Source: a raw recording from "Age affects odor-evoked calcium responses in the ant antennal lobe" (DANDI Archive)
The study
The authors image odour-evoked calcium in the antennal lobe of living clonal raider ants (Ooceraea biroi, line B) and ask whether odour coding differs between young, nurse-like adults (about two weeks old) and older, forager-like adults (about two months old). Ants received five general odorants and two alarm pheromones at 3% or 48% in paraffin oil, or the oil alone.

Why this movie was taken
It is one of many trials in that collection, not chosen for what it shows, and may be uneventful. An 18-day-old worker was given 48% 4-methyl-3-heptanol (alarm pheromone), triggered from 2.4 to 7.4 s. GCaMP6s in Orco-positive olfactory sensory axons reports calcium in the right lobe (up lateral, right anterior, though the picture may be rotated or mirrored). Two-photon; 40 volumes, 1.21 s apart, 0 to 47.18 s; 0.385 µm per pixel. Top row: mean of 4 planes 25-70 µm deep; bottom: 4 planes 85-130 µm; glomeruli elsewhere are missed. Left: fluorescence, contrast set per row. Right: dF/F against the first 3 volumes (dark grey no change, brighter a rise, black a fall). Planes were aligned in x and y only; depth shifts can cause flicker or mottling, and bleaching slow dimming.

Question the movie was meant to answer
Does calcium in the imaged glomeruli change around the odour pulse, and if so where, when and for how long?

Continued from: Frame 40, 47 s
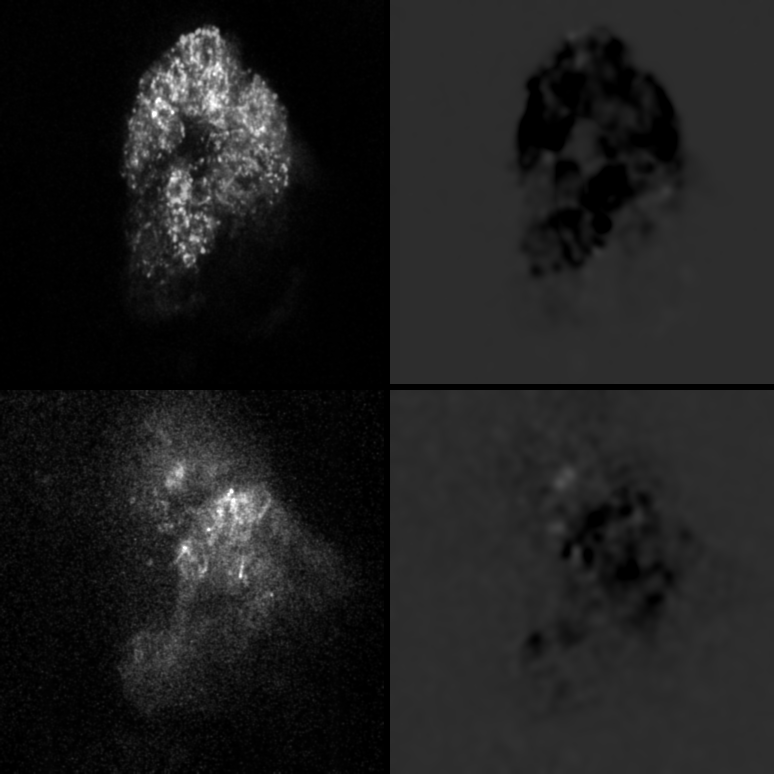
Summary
Orco-positive sensory axons carry odour signals from the antenna into glomeruli of the antennal lobe. Odour-driven spikes let calcium into their terminals, which brightens GCaMP6s and triggers transmitter release onto unlabelled projection neurons and interneurons. The first three volumes (0-2 s) already flickered as the terminals' grain rearranged. An isolated deep glomerulus toward the broad tip brightened from 2 to 8 s, but it began before odour was likely to arrive and tracked the lobe's position. At about 10-11 s, 2-4 s after the valve closed, two deep glomeruli brightened by about 65-70%: a small neighbour of a ring-shaped glomerulus beside the main cluster, and one in the separate lower group. The neighbour then stayed unevenly raised until about 30-35 s. The ring rose only briefly, to little more than its level at 0 s. Throughout, glomerular outlines changed along with brightness, and the shallower pattern at 17 s came close to that of 1 s, so the lobe moved in depth. The isolated glomerulus rose again at 35, 39-45 and, weakly, 47 s. The shallower lobe ended about a fifth dimmer, probably through bleaching plus lasting drift.

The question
The movie answers this only partly. No glomerulus in the shallower planes gives a clear response to 48% 4-methyl-3-heptanol, and none anywhere shows a convincing one during the pulse itself. Two deep glomeruli probably respond late, from about 8-10 s (moderate confidence): their peaks are not explained by the shallower tissue's changing pattern, and in another trial of this ant with the same pheromone the neighbour also brightens, peaking near 13 s, whereas with ethylpyrazine it dims. A second ant of similar age given the same pheromone shows two deep glomeruli rising from about 6 s, peaking near 10 s and fading over some 20 s, so a delayed, slow response is plausible; a third shows none obvious. Duration here is perhaps 20 s or more for the neighbour and a few seconds for the other, but movement makes both uncertain. Responses in unimaged glomeruli cannot be excluded.

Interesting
1. The isolated deep glomerulus is raised at 2-8 s, 35 s, 39-45 s and 47 s. It may be crossing the imaged depth, or its receptor population may fire spontaneously. Movement is likelier (fairly high confidence): its brightness follows the shallower pattern, and it also jumps at about 2 s, then fluctuates, in this ant's ethylpyrazine trial. A calcium-insensitive label in the same axons, or silencing the antenna, would settle this.

2. The pheromone candidates peak after the valve closes, and one fades over about 20 s. Slow odour delivery and clearing, sustained firing, or slow calcium removal in the terminals could cause this, with movement added on top (low confidence in choosing between them). Measuring odour at the antenna with a photoionisation detector, while repeating trials with and without odour, would separate them.

3. Several glomeruli appear as rings, including one beside the narrow-end cluster that is clearest at 1 and 17 s. Sensory axons may end mainly in the outer region of the glomerulus, as in honeybees (PMC4148592; moderate confidence, because a changing slice also alters outlines). High-resolution stacks with sensory axons, projection neurons and synapses co-labelled would show this.

